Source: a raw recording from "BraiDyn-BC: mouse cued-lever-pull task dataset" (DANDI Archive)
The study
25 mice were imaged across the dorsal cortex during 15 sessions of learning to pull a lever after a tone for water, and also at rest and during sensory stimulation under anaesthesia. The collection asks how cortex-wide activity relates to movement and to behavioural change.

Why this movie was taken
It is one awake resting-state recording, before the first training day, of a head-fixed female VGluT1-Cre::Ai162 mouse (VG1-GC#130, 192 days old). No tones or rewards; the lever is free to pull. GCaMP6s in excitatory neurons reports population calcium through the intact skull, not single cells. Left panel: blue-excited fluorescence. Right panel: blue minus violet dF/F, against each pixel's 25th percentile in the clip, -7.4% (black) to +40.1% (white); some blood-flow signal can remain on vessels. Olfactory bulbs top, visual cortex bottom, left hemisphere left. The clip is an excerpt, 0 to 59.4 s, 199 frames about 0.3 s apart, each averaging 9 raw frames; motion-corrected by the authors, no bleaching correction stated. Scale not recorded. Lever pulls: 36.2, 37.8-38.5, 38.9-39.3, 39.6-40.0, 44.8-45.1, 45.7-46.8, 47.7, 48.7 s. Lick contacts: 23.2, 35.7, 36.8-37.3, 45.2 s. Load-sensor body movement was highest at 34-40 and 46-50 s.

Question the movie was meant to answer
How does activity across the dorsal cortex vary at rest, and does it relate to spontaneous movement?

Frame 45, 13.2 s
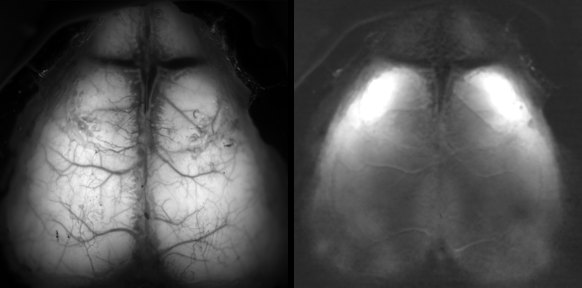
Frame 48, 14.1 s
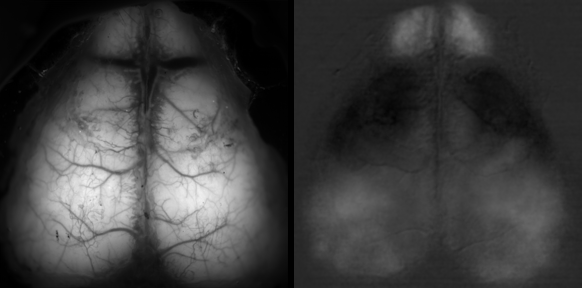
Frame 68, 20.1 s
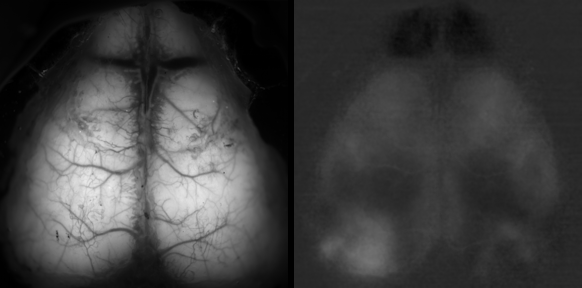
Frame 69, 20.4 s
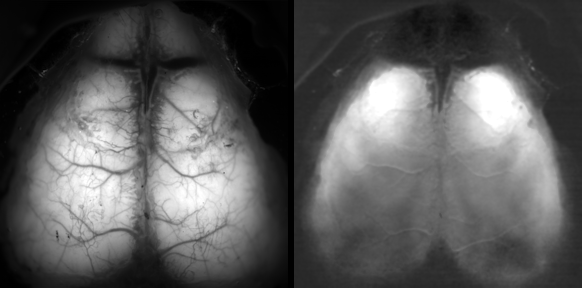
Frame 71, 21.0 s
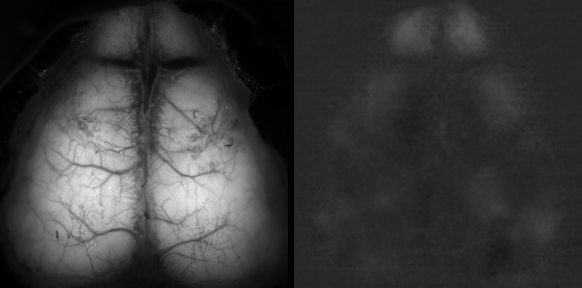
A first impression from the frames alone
Anterolateral frontal cortex ignites repeatedly as a near-stereotyped bilateral discharge that spares visual cortex, in a line not tested for aberrant events. Seen: at 13.2, 20.4 and 30.9 s the same mirror-image frontal fields rise to about 30% or beyond the 40% display limit. The map tapers along the lateral margins and largely spares visual cortex; no pull or lick is logged at onset. The notes add 17.4, 26.1 and 55.5 s. Known: aberrant events in some GCaMP6 lines are brief, exceed 10%, are bilateral and are largest anterolaterally (PMC5604087). Inference: this is either epileptiform synchrony in VGluT1-Cre::Ai162 or an orofacial or spontaneous network state that the sensors miss. Either reading matters to users of the dataset.

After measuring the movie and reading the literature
Brief frontal brain flashes in one resting mouse
In one minute of rest, one mouse's front-side cortex flashed brightly on both sides eight times for about two-thirds of a second, and five clips from four other mice had no flash that large and brief there; whether this is drowsy slow-wave activity or an epilepsy-like side effect was not testable.

What causes these events is untested: field potentials, pupil and face video were not available. What is seen is this.

In one minute of rest, the anterolateral frontal cortex of mouse VG1-GC#130 brightened on both sides eight times, for 0.5-0.8 s, by 17-41% dF/F; seven exceeded 26%. The events are present in the blue channel alone and residual image shift was at most 0.14 pixel. Averaging nine raw frames can blunt them and hides their onset order, but cannot create them. The excerpt is one minute of ten, so the rate may not hold for the session.

The 'stereotyped, sparing visual cortex' wording holds for 6 of 8. Two events fill visual cortex as well, and two further brief events are occipital only. This cortex produced a family of brief bilateral events, dominated by a frontal form.

The same measure found 0 such frontal events in each of five clips from four other mice, for all 25 placements of the region. Loosening the width to 1.5 s admits one in a task clip; lowering the height to 10% gives 9 here against 0-2 elsewhere. Only one comparison is rest; it had 54 quiet seconds and none. One mouse against one resting mouse cannot separate animal from state.

Two readings remain. The events fit the published imaging description of epileptiform activity in GCaMP6 transgenics and are 1.3-3.1 times this animal's largest wide frontal peak, in its movement epoch. Alternatively they are synchronous events of quiet wakefulness or drowsiness: none so large occurred during vigorous movement, maps varied, and resting mice show slow waves and often fall asleep. An olfactory-bulb rise followed five of eight events but not the other three; the test was post hoc. Load was slightly higher in event bins than in other quiet bins, 0.83 against 0.60, so small movements are possible. I favour state over epileptiform activity, 50% against 35%, without a decisive test.

The reader's 'line not tested' is wrong: the dataset paper says its animals showed no aberrant short, large calcium activity, citing Fig. S2, which I could not see. The nearest known result is Steinmetz 2017 (PMC5604087). What is left as new is narrow: one clip, from a collection described as free of such events, contains eight that meet the published imaging criteria. The dataset's face videos and this mouse's other sessions could test movement and persistence; field potentials would be needed for abnormal synchrony.

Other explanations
1. Epileptiform (interictal-like) events of GCaMP6 transgenics, about 35%. For: >10%, brief, about 0.13 Hz, bilateral, AL-centred, separated from other AL peaks, as in the published imaging criteria; Slc17a7-Cre (the VGluT1 gene) with Camk2a-tTA;Ai93 had 1 of 5 affected mice; Ai162 also carries tTA. Against: the authors say their animals showed none; 0 of 5 other movies; 2 of 8 maps global and separate occipital-only events; no field potential.
2. Orofacial or whisker movement alone, about 13%. For: AL location, bulb rise after five events, slightly raised load. Against: AL responses around logged pulls and licks are smaller (12-13%). Test not possible: face video not available.
3. Motion, display, averaging or blood-flow artefact, about 2%. Against: shift <=0.14 px, present in blue alone, not vessel-shaped.

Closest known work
Nearest: PMC5604087 (Steinmetz 2017, opened). Same: brief, >10%, bilateral, anterolateral events at about 0.1-0.5 Hz, usually weak in visual cortex. Differs: Ai162 does not appear in the table passages read; there field potentials confirmed the events. Left as new: one Ai162 clip meeting the imaging criteria, cause unproven.
PMC12307678 (opened): same animals; states none seen.
PMC5401891 (opened in passages): slow-wave motifs towards waking, voltage imaging; its window missed far frontal cortex.
PMC9653484 (opened in passages): wide-field Thy1-GCaMP6s across sleep; no such events in passages read.
PMC7758068 (opened in passages): head-fixed mice frequently fall asleep.
PMC6086366 (Daigle 2018, cited for Ai162; could not be opened): content on Ai162 unchecked.

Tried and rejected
Duplicate frames, motion and violet subtraction as causes: rejected. ROI choice: 7-9 events in main, 0 elsewhere over 25 shifts. AL dip before the events: not different from random quiet frames, dropped. Bulb rise after all eight: narrowed to 5 of 8; the first-six circular-shift result (none of 107 shifts as large) is post hoc. Onset order of AL against lateral margin: inconsistent at 0.3 s resolution. Searches for Ai162 epileptiform reports found only Steinmetz 2017 as relevant; checks gave sleep and slow-wave papers. Not available: face video, pupil, other sessions of this mouse, anaesthesia sessions, Fig. S2.

